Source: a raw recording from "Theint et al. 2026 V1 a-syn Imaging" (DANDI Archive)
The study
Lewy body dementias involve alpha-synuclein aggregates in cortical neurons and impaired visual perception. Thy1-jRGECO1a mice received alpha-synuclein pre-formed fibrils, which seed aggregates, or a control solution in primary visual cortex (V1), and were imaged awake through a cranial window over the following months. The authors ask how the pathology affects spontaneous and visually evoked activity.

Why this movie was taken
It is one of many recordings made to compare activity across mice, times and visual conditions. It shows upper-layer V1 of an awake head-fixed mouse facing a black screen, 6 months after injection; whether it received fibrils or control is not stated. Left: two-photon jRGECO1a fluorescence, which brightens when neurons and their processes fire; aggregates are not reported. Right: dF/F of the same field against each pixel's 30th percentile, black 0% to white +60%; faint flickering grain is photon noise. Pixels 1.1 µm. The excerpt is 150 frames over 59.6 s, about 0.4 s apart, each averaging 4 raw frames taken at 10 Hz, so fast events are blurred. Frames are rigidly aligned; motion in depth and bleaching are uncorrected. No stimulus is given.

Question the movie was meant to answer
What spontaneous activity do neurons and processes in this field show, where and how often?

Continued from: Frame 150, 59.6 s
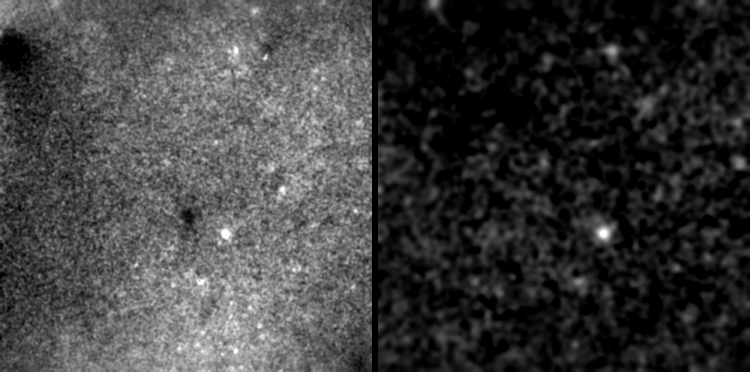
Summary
Upper-layer V1 neuropil is a mesh of dendrites and axons, probably mostly from excitatory cells. Spikes and synaptic input admit calcium, jRGECO1a brightens, and the signal dims as pumps and buffers clear the calcium, halving in about 0.11-0.18 s in cell bodies of Thy1-jRGECO1a mice [PMC6181368]. With only a black screen in view, this activity should reflect recurrent, thalamic and state-related input.

Over the minute, single small processes, probably boutons or dendrites crossing the plane, lit briefly and mostly at different times. One beside the central vessel fired again and again, strongly at 6.4, 8.4, 11.2-12.0, 38.4-38.8 and 49.6 s and more weakly at 17.2, 21.2, 35.6 and 46.0 s. Another, toward the edge opposite the large vessel, fired at 3.6, 8.0, 16.8, 24.8, 41.2, 43.6-44.0 and 53.6 s, and a near-edge process at 7.6, 18.4-20.0, 34.4 and 43.6 s. The neuropil rose weakly, by about 6-10%, across most of the section on about eleven occasions, among them 11.6, 16.8, 23.2, 26.8, 31.2, 38.4-39.2 and 58.8 s, each for one to a few frames.

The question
The movie answers this largely for the field, though not for cells. About 75 local peaks stood at least 30% above their surroundings, at about 50 spots, of which about 14 lit more than once; no dips of that size occurred. They were about four times denser beyond the central vessel, toward the near edge and away from the large vessel, than around the large vessel, partly perhaps because more labelled processes lie in focus there. Most lasted 0.4-0.8 s, some 1-2 s or more. Few coincided: never more than four strong peaks in one frame, and their number did not follow the neuropil level. No strong field-wide burst appears.

Depth motion is a limited problem: the fixed texture of the tissue held steady through most of the minute, with slight losses near 13-14, 39.6-40.8 and 58.4-59.6 s, where single events are less secure. No soma is outlined, several spots may belong to one neuron, and spike number is unknown, so cellular firing rates are unavailable. With treatment unstated, nothing here bears on alpha-synuclein.

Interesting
1. A few processes are repeat firers with variable responses, each returning at one fixed spot over the minute. This could reflect bursts of different length or changing synaptic drive. Confidence is high that the spots recur, moderate that each is one process. Fast volumetric imaging with a static structural marker would track the same process and correct for depth.

2. A row of puncta spanning more than 100 µm lit together at 17.2-17.6 s, as boutons of one axon might, but one of them lit alone at 19.6 s. Two neighbouring processes likewise peaked about 0.4 s apart (29.6 and 30.0 s), which suggests separate inputs. Confidence is low to moderate. Faster imaging with sparse labelling, to trace each process to its parent cell, would test it.

3. Single processes can fire strongly while the neuropil is nearly silent (4.8-5.2 and 41.2 s), and broad rises can pass without matching bursts in most of them. The broad rises are shared by all parts of the field and did not depend on vessel sharpness, which favours common input or arousal; small fluctuations in illumination are not excluded. Confidence is moderate. Recording running and pupil size alongside a calcium-insensitive fluorophore would test this.

